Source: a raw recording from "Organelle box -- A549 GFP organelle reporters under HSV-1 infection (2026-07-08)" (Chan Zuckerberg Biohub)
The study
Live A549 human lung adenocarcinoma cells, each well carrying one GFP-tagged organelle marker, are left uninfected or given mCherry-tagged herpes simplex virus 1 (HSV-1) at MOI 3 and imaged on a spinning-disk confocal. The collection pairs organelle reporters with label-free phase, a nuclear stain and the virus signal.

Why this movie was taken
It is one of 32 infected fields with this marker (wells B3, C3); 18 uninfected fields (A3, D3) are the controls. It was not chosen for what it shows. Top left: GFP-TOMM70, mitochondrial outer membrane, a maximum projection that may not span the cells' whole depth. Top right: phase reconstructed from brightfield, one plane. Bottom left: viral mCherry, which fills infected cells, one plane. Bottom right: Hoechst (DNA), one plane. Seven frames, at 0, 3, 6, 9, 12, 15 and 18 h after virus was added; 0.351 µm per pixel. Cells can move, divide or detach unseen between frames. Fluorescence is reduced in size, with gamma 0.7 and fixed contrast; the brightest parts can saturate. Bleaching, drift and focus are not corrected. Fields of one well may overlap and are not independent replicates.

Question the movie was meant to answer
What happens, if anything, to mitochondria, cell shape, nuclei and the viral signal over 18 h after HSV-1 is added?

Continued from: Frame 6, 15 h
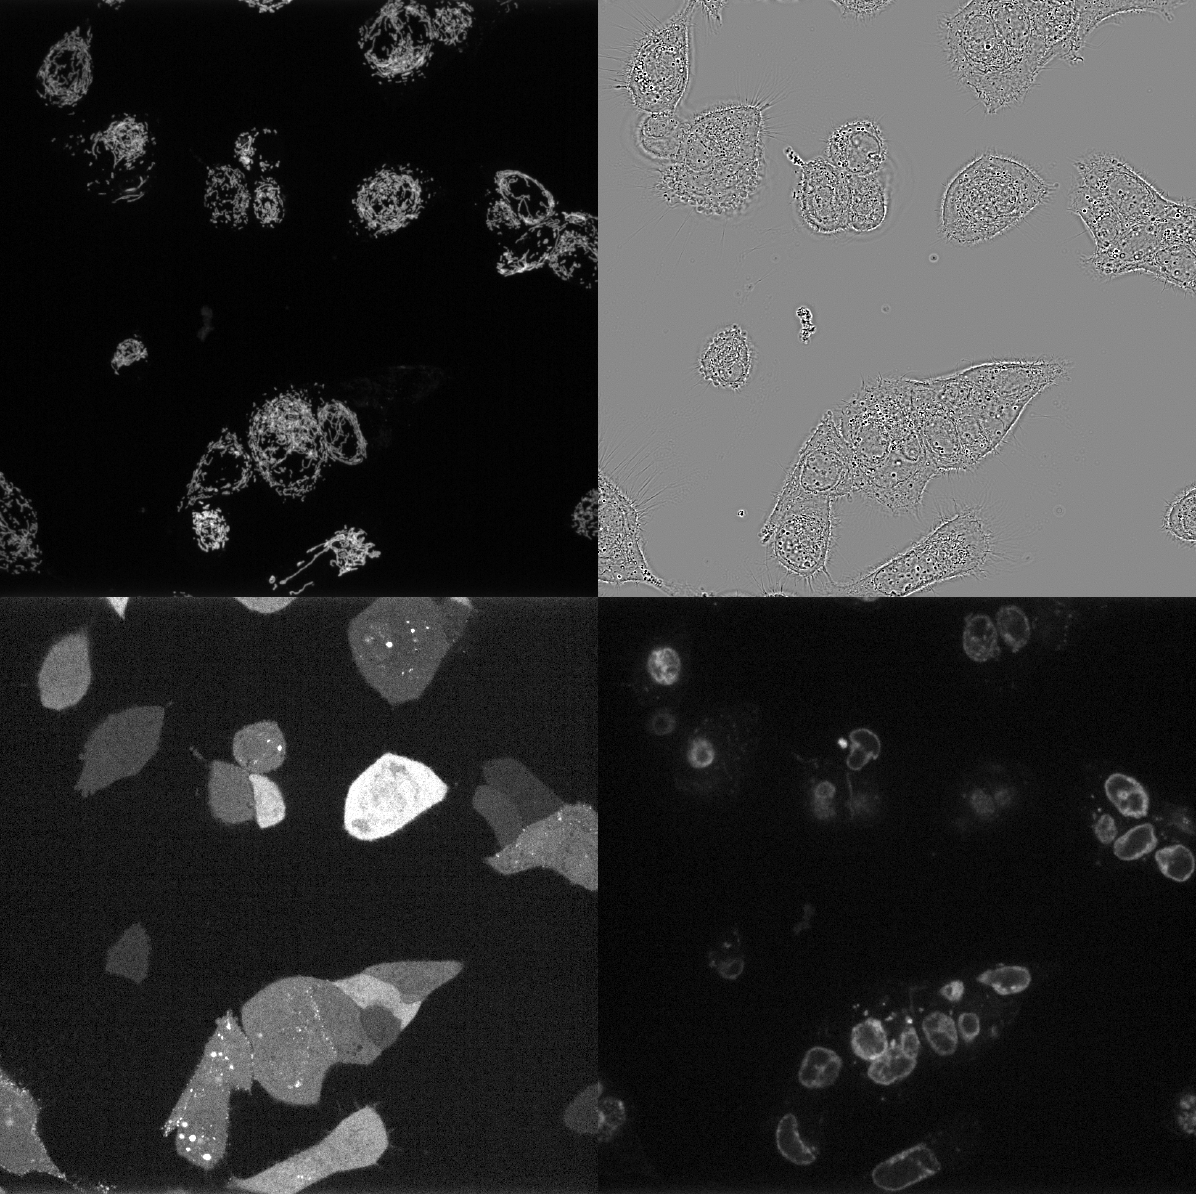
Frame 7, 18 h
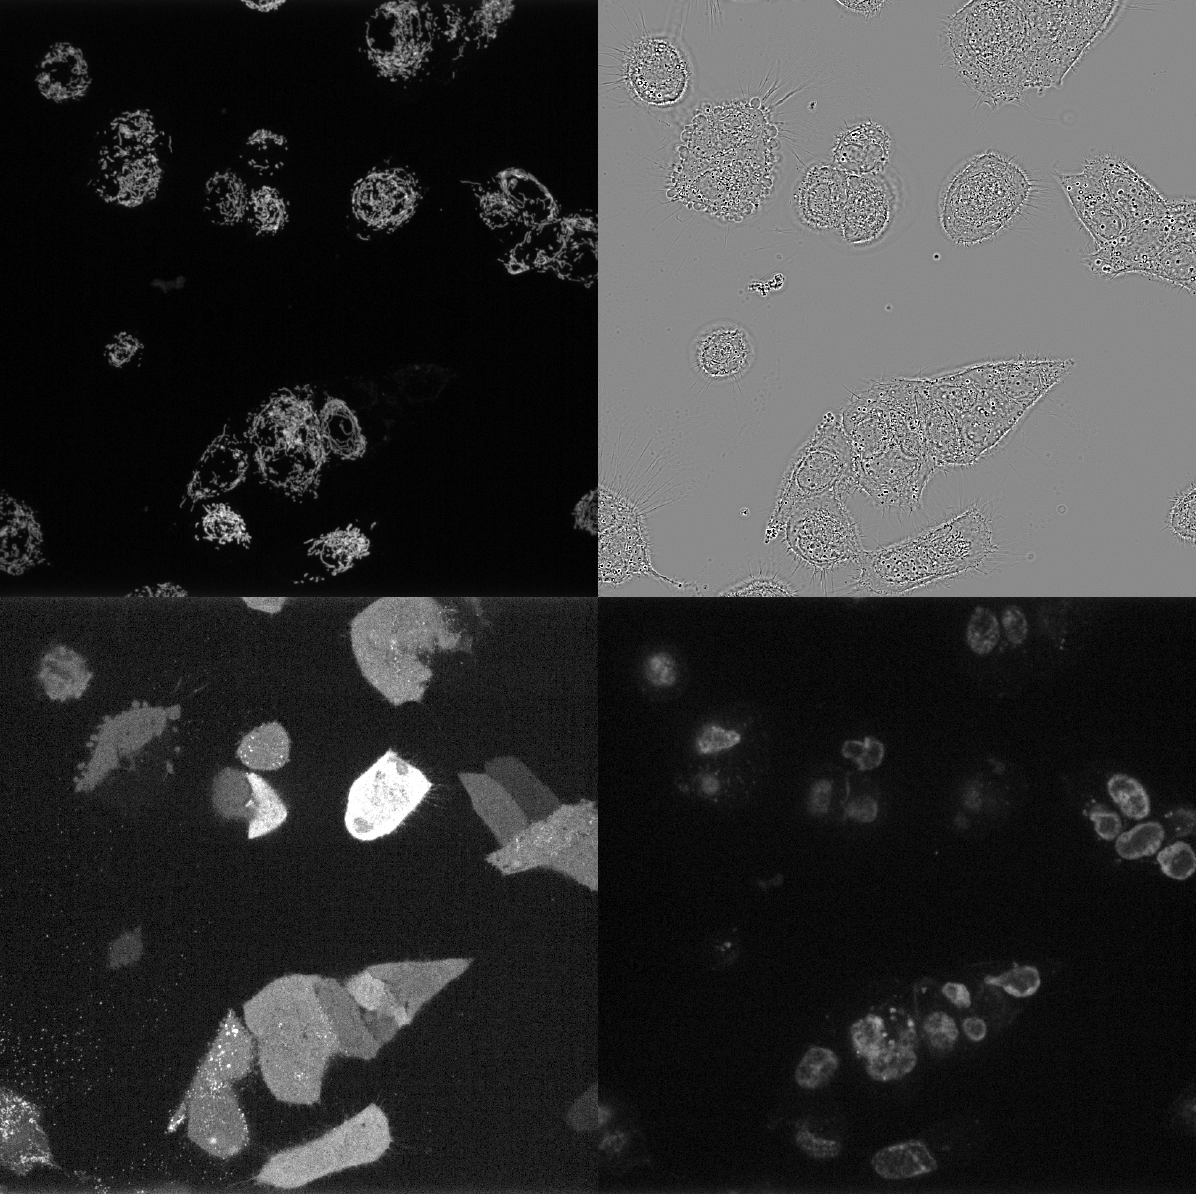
The infection is now well into its late phase, and several cells are rounding as mitochondrial fragmentation becomes clearer. The upper-left and small isolated cells have rounded, and the large upper-left cell blebs along its edge. It still has an internal border, two nuclei and two mitochondrial networks, as at 9 h, and mCherry is strong on one side and faint on the other: probably two cells pressed together or overlapping rather than fused. The two large lower cells again differ sharply in mCherry, also against fusion.

Mitochondria are short in the upper-left pair and the tapered lower-left cell. In the elongated bottom cell, a row of short pieces replaces two long threads, through fission, failed fusion or retraction, while a tangled network remains. The right island and one lower cell stay threadlike. Uninfected cells keep dense networks around the nucleus and another infected well shows widespread shortening, so fragmentation is probably part of infection, as reported for HSV-1 [PMC8609356].

More than a hundred mCherry specks dot the substrate, nearly all on ground that cells had covered earlier. They could be membrane left by retracting cells, shed virus or vesicles. Fine cell protrusions are also visible in mCherry for the first time, so a plane nearer the substrate may have exposed them. Large puncta in the upper cell have given way to finer ones, which weakens steady endolysosomal accumulation.

Nuclei look more mottled and less cleanly ringed, perhaps because of the same focal shift.

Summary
These A549 cells appear to pass through an unsynchronised HSV-1 infection: the virus expresses its genes and replicates its DNA in the nucleus while the host reorganises its chromatin, cytoskeleton and mitochondria. At 0–3 h no cell showed mCherry, and the cells carried mostly threadlike mitochondria, with some compact or blebbed from the start. At 6 h many pulled in their edges just as one cell became faintly mCherry-positive. By 9 h the central pair and several others were clearly positive; by 15 h almost every cell was, although levels differed sharply between neighbours. Cell cover fell from about 60% of the field to 42% by 9 h and stayed near 40%; a few cells re-spread at 12 h, but the population did not recover. The broad left-edge cell withdrew at 15 h. Ringed nuclei, suspected at 9 h, were common at 15 h, consistent with viral replication compartments pushing chromatin outward. Mitochondria first gathered around nuclei as threads, then shortened in several cells by 15–18 h. By 18 h some cells had rounded or blebbed and nuclei looked more mottled, yet most cells remained attached.

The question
This movie, read against other fields, answers it largely. Viral expression is clear: absent at 0 h, barely detectable at 6 h, obvious at 9 h and nearly universal by 15 h; uninfected fields stay dark. Cells retract from 6 h and do not regain their area, whereas three uninfected fields kept spreading to about 90% cover and two other infected fields shrank, so loss of cover is associated with infection although single-cell shape is a weak sign of it. Nuclei become ringed by 15 h, rarely so in controls; Hoechst also dims without virus, so dimming is not evidence of infection. Mitochondria reposition with the cytoplasm, then shorten in some cells, while the right island stays threadlike. Controls inspected keep dense perinuclear networks and another infected well shows the same late shortening, so a link to infection is likely, although cell density also differs. No field here tests which viral step causes any of these changes.

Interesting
1. Chromatin reorganisation does not track mCherry level. At 15 h the right island has strongly ringed nuclei, yet its upper cells are dim. Reporter amount may be a poor measure of replication stage. Moderately sure; stain for ICP8 and viral DNA in fixed cells, and measure both against mCherry.

2. Mitochondria may pass through two phases. In the central pair, dense groups at 0 h loosened into threads by 6 h, were still partly threadlike at 9 h, and became mostly short pieces at 15 h, when mCherry was near its brightest. Retraction with intact threads may thus precede fission or failed fusion. Moderately sure, though the projection can merge neighbouring elements; test by photoactivating matrix GFP, with membrane-potential and Drp1 measurements.

3. Retracting infected cells may leave mCherry material behind. More than a hundred specks appear at 18 h, nearly all on ground that cells had covered earlier, and they are almost absent from two other infected fields. They could be membrane residue, virions or vesicles, and a focal plane nearer the substrate may have revealed them. Sure of the specks, unsure of identity or time of release; test with capsid and membrane labels, z-stacks and faster imaging.

